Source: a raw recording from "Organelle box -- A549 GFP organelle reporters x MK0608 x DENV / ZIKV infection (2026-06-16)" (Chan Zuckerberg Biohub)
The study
Live human A549 lung adenocarcinoma cells, each well carrying one GFP organelle marker and one mCherry virus reporter, are filmed with or without dengue or Zika virus, in vehicle (DMSO) or MK-0608, an inhibitor of viral genome replication.

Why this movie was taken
It is one of 16 fields of the dengue-infected, DMSO-treated well C1; uninfected and drug-treated wells were filmed for comparison. Fields may overlap and are not independent replicates. Top left: GFP-SEC61B, an endoplasmic reticulum marker (maximum projection, perhaps not the full cell depth). Top right: label-free phase, one plane. Bottom left: mCherry pAL40, a dengue infection sensor; from general knowledge, not the record, such sensors are anchored in the endoplasmic reticulum and enter the nucleus once cut by the viral protease. Bottom right: merge, GFP green, mCherry magenta. Spinning-disk confocal, 0.353 µm per pixel; four frames, at 0, 6, 12 and 18 h after the first. Filming began a few hours after virus addition; exact delay and dose are not given. Cells may move, divide or detach unseen between frames. Display is gamma 0.7 with fixed contrast and bright parts can saturate; bleaching, drift and focus are uncorrected.

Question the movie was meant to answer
Do the distributions of the sensor and of SEC61B, and the cells' shape or number, change over 18 h in this well, and if so when and in which cells?

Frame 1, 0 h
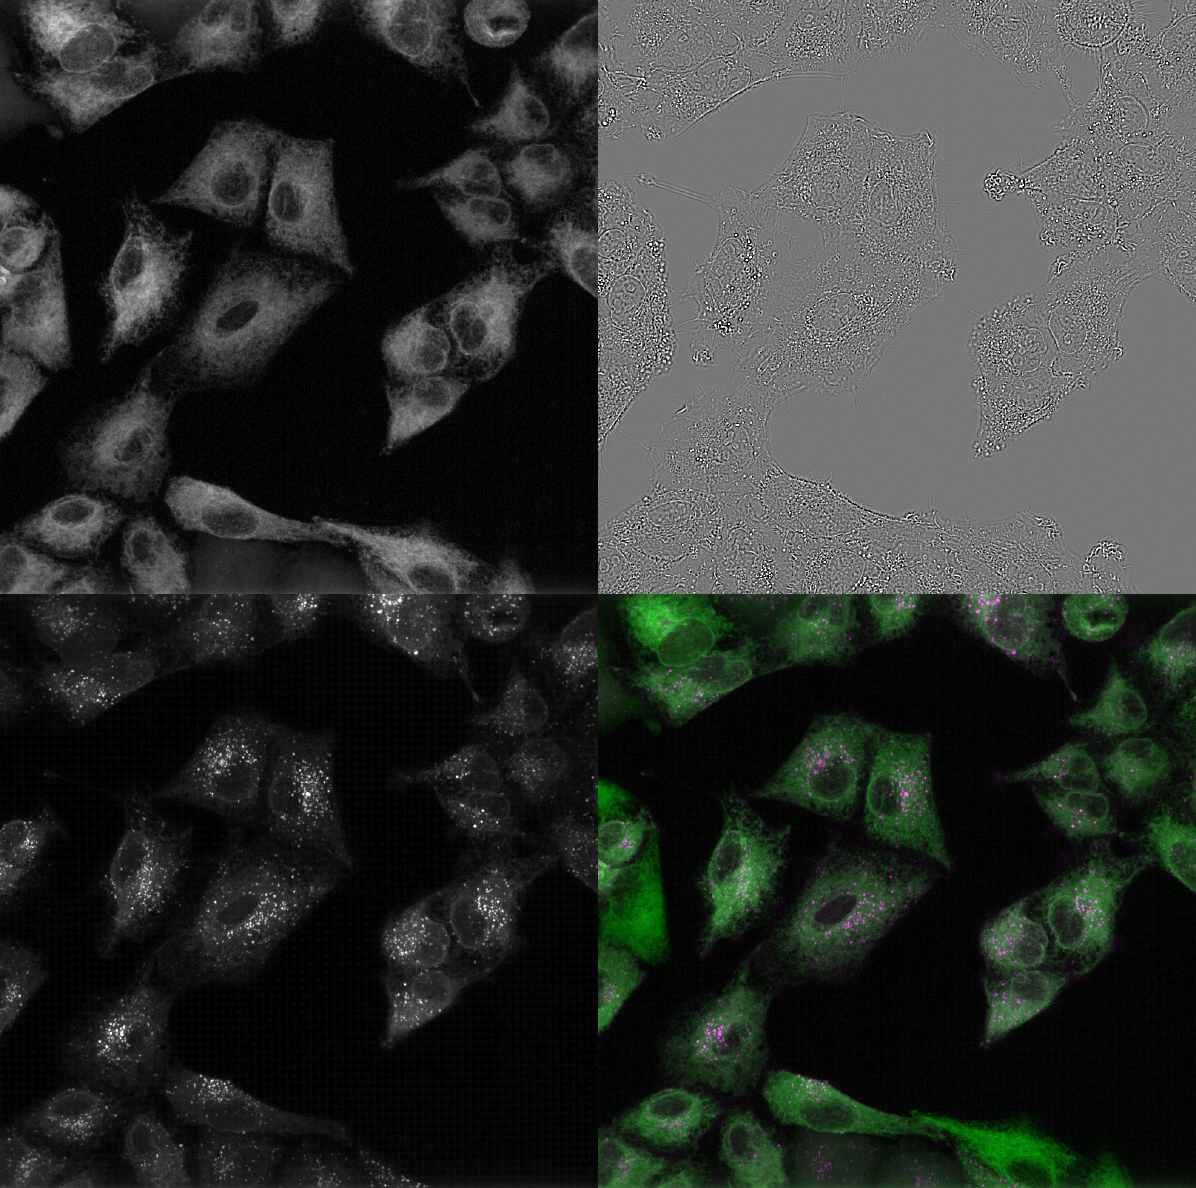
These A549 lung epithelial cells carry two reporters on the organelle dengue exploits. GFP-SEC61B, a subunit of the translocon, marks the endoplasmic reticulum (ER), a continuous network of nuclear envelope, perinuclear sheets and peripheral tubules. In other work, dengue translates its polyprotein at the ER, cuts it with NS2B-NS3 protease and folds the membrane into replication compartments. The sensor is probably tethered there too, so viral cleavage should release mCherry into the nucleus. With only DMSO present, nothing blocks replication, and the movie asks when, and in which cells, the sensor relocates and the ER reorganizes.

For now, no cell shows clear signs of established infection. SEC61B outlines nuclei and fades into a fine peripheral mesh, while the sensor gives a dim ER-like haze and nuclear rims. Nuclear interiors are darker than that haze in flat cells and about level with it in many compact ones, as in uninfected wells. The sensor's bright perinuclear puncta lack matching SEC61B spots; uninfected cells have them too, so they do not indicate infection and may be mCherry accumulating in lysosomes. Some SEC61B-positive cells, such as one at the left edge, have little sensor, so they could be infected without reporting it. A few nuclei are already folded or lobed, a baseline feature of these cells. The cells are mostly spread in subconfluent islands; one rounded cell excludes ER from a central bar, probably a metaphase plate. Virus may already have entered, but too little protease may have accumulated to detect.

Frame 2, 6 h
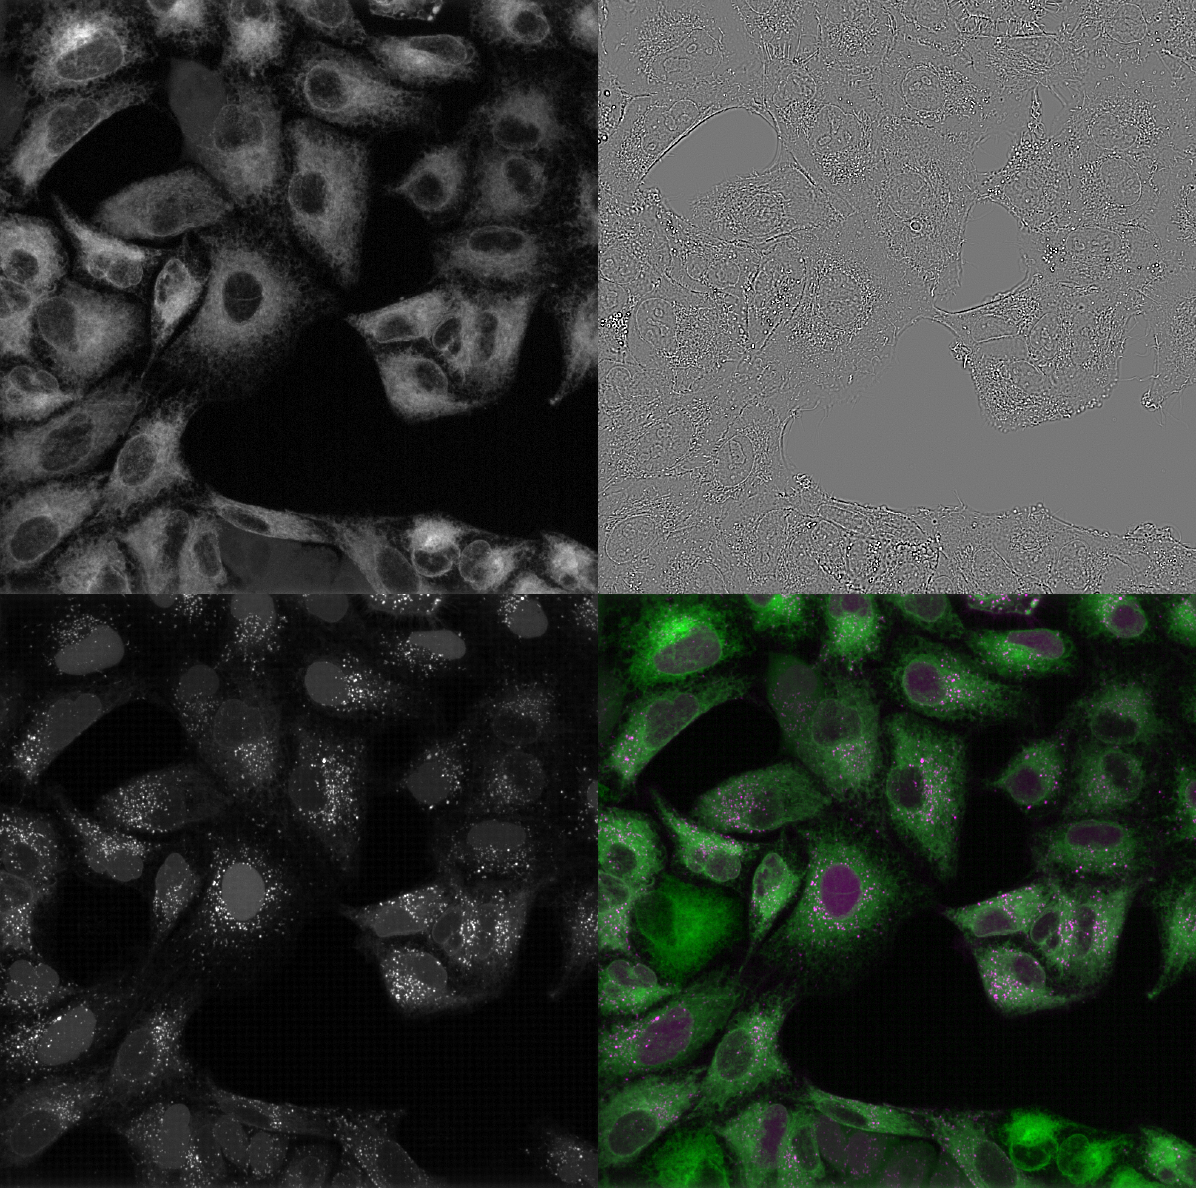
Dengue protease has probably become active in a substantial minority of these cells. About a third of the nuclei that could be scored now hold clearly more mCherry than the haze around them and others are partly filled, as expected if NS2B-NS3 has cut the sensor from the ER and freed it for import. The large central cell shows this most strongly: its nucleus, darker than its cytoplasm at 0 h, is about four times brighter, and SEC61B still rims it, so envelope rupture is an unlikely cause. An uninfected field shows no such filling at this time, which argues against virus-independent cleavage. In other work a comparable ER-anchored reporter began entering nuclei about 8 h after dengue infection [PMC9640912], compatible with filming that started a few hours after virus addition.

The response is uneven. Some neighbours, including two at the upper right, keep dark nuclei, perhaps because virus entered later, replicates more slowly or never infected them. The SEC61B-bright, sensor-poor cell on the left remains uninformative.

SEC61B remains largely reticular; dense juxtanuclear patches in a few cells could be early remodelling, but one existed at 0 h. Several nuclei are folded or lobed without any ER mass beside them. Cells remain spread and now occupy more of the gap, through migration and possibly division, without obvious widespread death.

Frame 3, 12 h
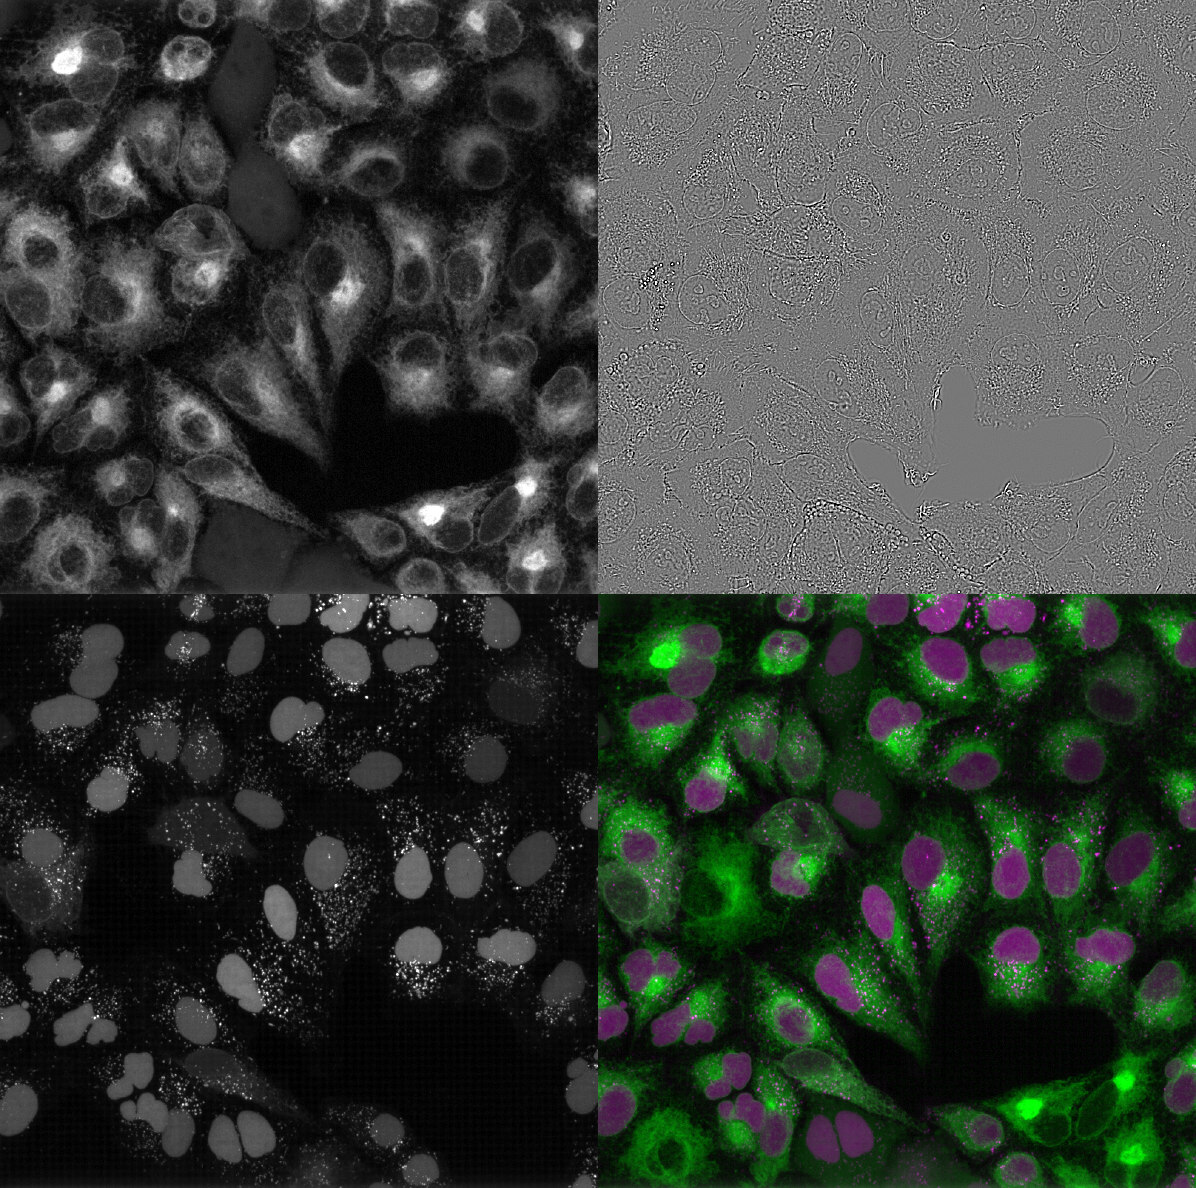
Dengue protease activity has probably spread through most of the culture. Most sensor-expressing cells now have strongly mCherry-filled nuclei and little cytoplasmic haze, as expected if NS2B-NS3 has cut much of the ER-anchored pool.

The ER is now reorganizing too. In most of these cells SEC61B has gathered into a dense mass on one side of the nucleus, leaving a thinner peripheral mesh. Such masses are rare at this time in uninfected and MK-0608-treated fields, including crowded ones, so thicker cytoplasm is unlikely to explain them. They probably reflect ER membrane drawn into or crowded around viral replication sites; in Zika-infected glioblastoma cells, SEC61B forms a dense perinuclear crescent that overlaps viral double-stranded RNA [PMC7708840]. Several nuclei are notched or lobed, some beside the mass, which may be pressing on them, although folded nuclei were present before any mass formed. Cells whose nuclei lack strong sensor, including a crumpled-looking one left of centre, mostly keep an even reticulum, linking the two changes. Sensor-poor cells at the lower right also have compact SEC61B masses, and the sensor-poor cell on the left, probably the one seen earlier, now has an ER crescent, so such cells may be infected without reporting it.

Cells have moved too far for most to be traced individually. They have largely closed the gap, and widespread death or detachment is not evident.

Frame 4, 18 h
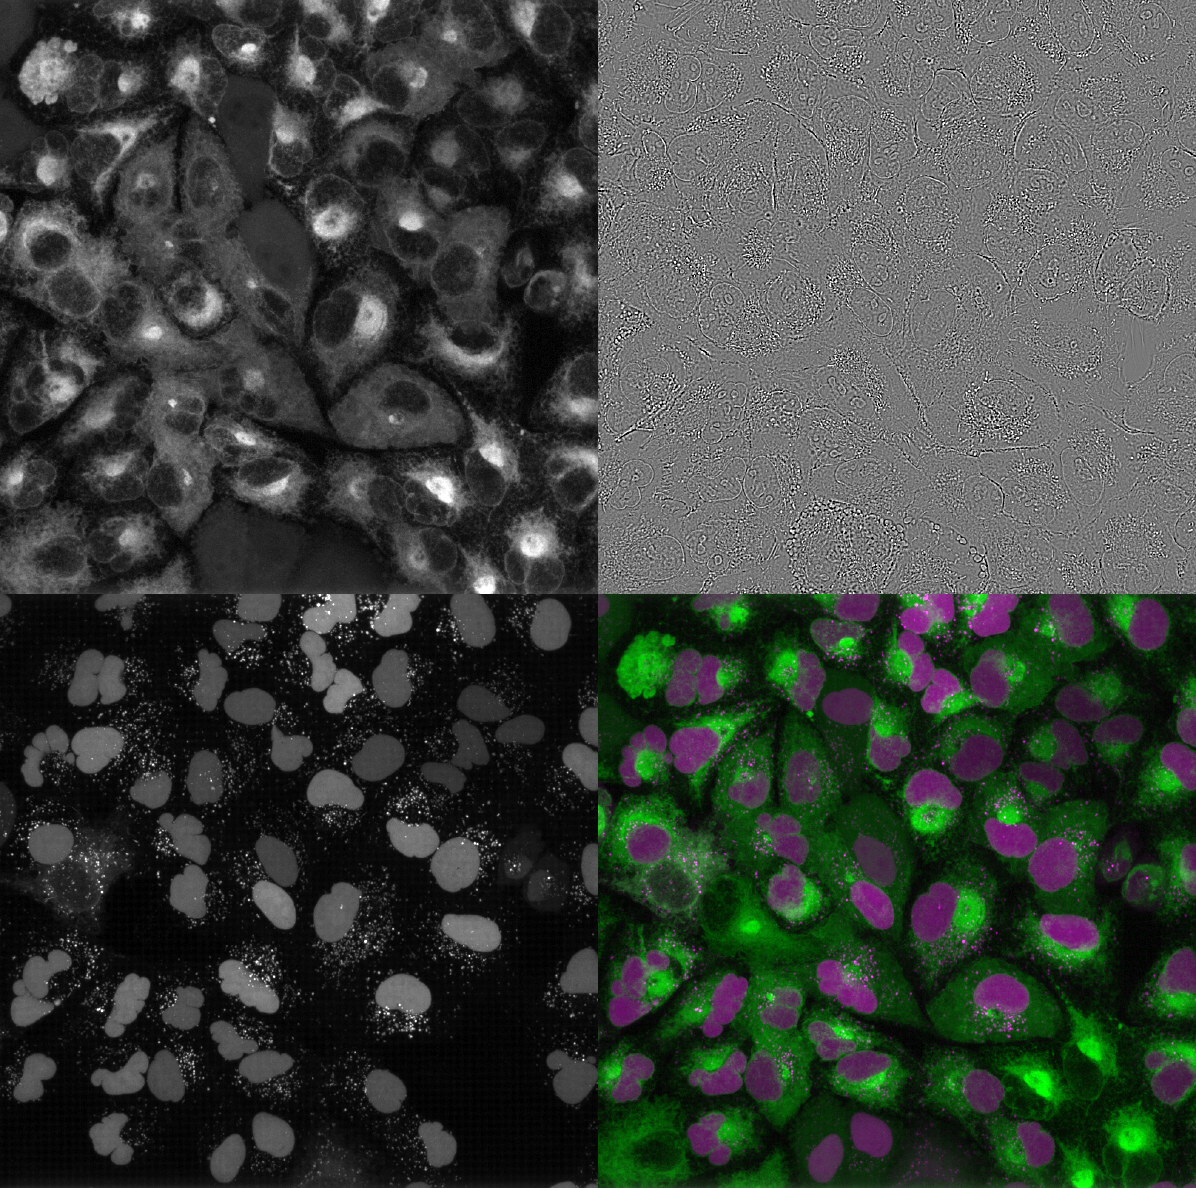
Infection has probably moved past its spreading phase into deeper remodelling: nearly every sensor-expressing cell now has an mCherry-filled nucleus, and filled nuclei are on average no brighter than at 12 h. One cell at the left still keeps its sensor in the cytoplasm, with a dark nucleus and an even ER, so it probably escaped or lags.

Many SEC61B masses are now tight juxtanuclear balls, some with darker centres, and more nuclei in this field are indented or lobed, many around them. This fits continued ER crowding around replication sites, though pressure from the mass is only inferred.

A second ER pattern has appeared. Several adjoining central cells now show smooth SEC61B signal out to their edges, sometimes with a small dense remnant. They differ from the dim, featureless cells present since 0 h, which are about half as bright and probably express little GFP. The smooth cells' nuclei stay about a third as bright as their cytoplasm, which argues against GFP freed into solution, since a protein that small should enter nuclei; ER too finely dispersed to resolve is more likely, and cell fusion is possible but unproven.

The gap is covered, partly by broad, flat cells. At the upper left a lobulated SEC61B body about 20 µm wide abuts a sensor-filled nucleus and overlies that cell's puncta; phase shows no separate rounded cell there, so it is more likely this cell's own ER breaking into blebs than a dying neighbour. A small, sharply edged pair at the right, with weak sensor in nuclei and cytoplasm, may be dying or newly divided. Mass detachment is absent.

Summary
Dengue makes its proteins and replicates its genome on the ER. These A549 cells report two consequences: the sensor probably leaves the ER for the nucleus once viral protease cuts it, and SEC61B shows the ER itself. At 0 h the sensor was a dim ER-like haze with puncta, nuclei were dark or about level with the haze, and the ER was reticular. By 6 h about a third of scored nuclei had clearly filled with sensor and others partly, while most ER remained reticular. By 12 h most sensor-expressing cells had strongly filled nuclei, and most of these had gathered SEC61B into a mass beside the nucleus. By 18 h nearly all sensor-expressing cells had switched; many masses were compact, more nuclei were lobed, and several central cells had smooth SEC61B throughout. Protease activity therefore probably became detectable before widespread ER remodelling, as expected if remodelling needs more viral protein. The cells meanwhile covered the gap by spreading, migrating and perhaps dividing, without mass detachment.

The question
Largely answered. Both distributions change clearly. Sensor enters many nuclei between 0 and 6 h, unevenly, and most sensor-expressing cells by 12 h. SEC61B condenses mainly between 6 and 12 h, usually in cells with filled nuclei; smooth SEC61B appears mainly between 12 and 18 h. Cell-free area falls from roughly 40% to almost none and the field holds more cells at 18 h, but division cannot be separated from migration. Three uninfected fields crowd similarly yet show no strongly filled nuclei at 18 h and few dense ER masses, so crowding and time in culture do not explain these changes. In one dengue field with MK-0608, nuclear filling was later and weaker and dense masses stayed rare, linking the masses to replication. A second field of this well repeats both changes but is not an independent replicate. Six-hour gaps prevent most cells from being followed or exact onset from being timed, and sensor-poor cells cannot report infection.

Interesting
1. Smooth SEC61B fills adjoining cells at 18 h, sometimes with a dense remnant. Their nuclei stay dark, which argues against GFP cleaved from its anchor and leaves fine ER fragmentation or fusion. The pattern is clear, its cause is not; flat, fairly smooth cells also occur in uninfected fields, and dim ones present throughout may express little GFP. A second ER membrane marker, photobleaching, electron microscopy and a membrane dye would separate these.

2. Nuclei become notched or multilobed, many beside ER masses (12 and 18 h). The mass or its cytoskeleton may deform them, or division may have failed. But folded nuclei existed at 0 h, occur in uninfected wells, and did not clearly increase from 12 to 18 h in a second field of this well, so causation is a guess. Frequent imaging with lamin and microtubule labels, plus microtubule disruption, would test it.

3. A cell at the left keeps cytoplasmic sensor, a dark nucleus and an even ER at 18 h; a similar cell nearby at 12 h may be the same one. It may have escaped entry, restricted replication or carry an uncleavable sensor. Confidence is low from one cell. Staining for NS3 and double-stranded RNA after tracking would distinguish these.

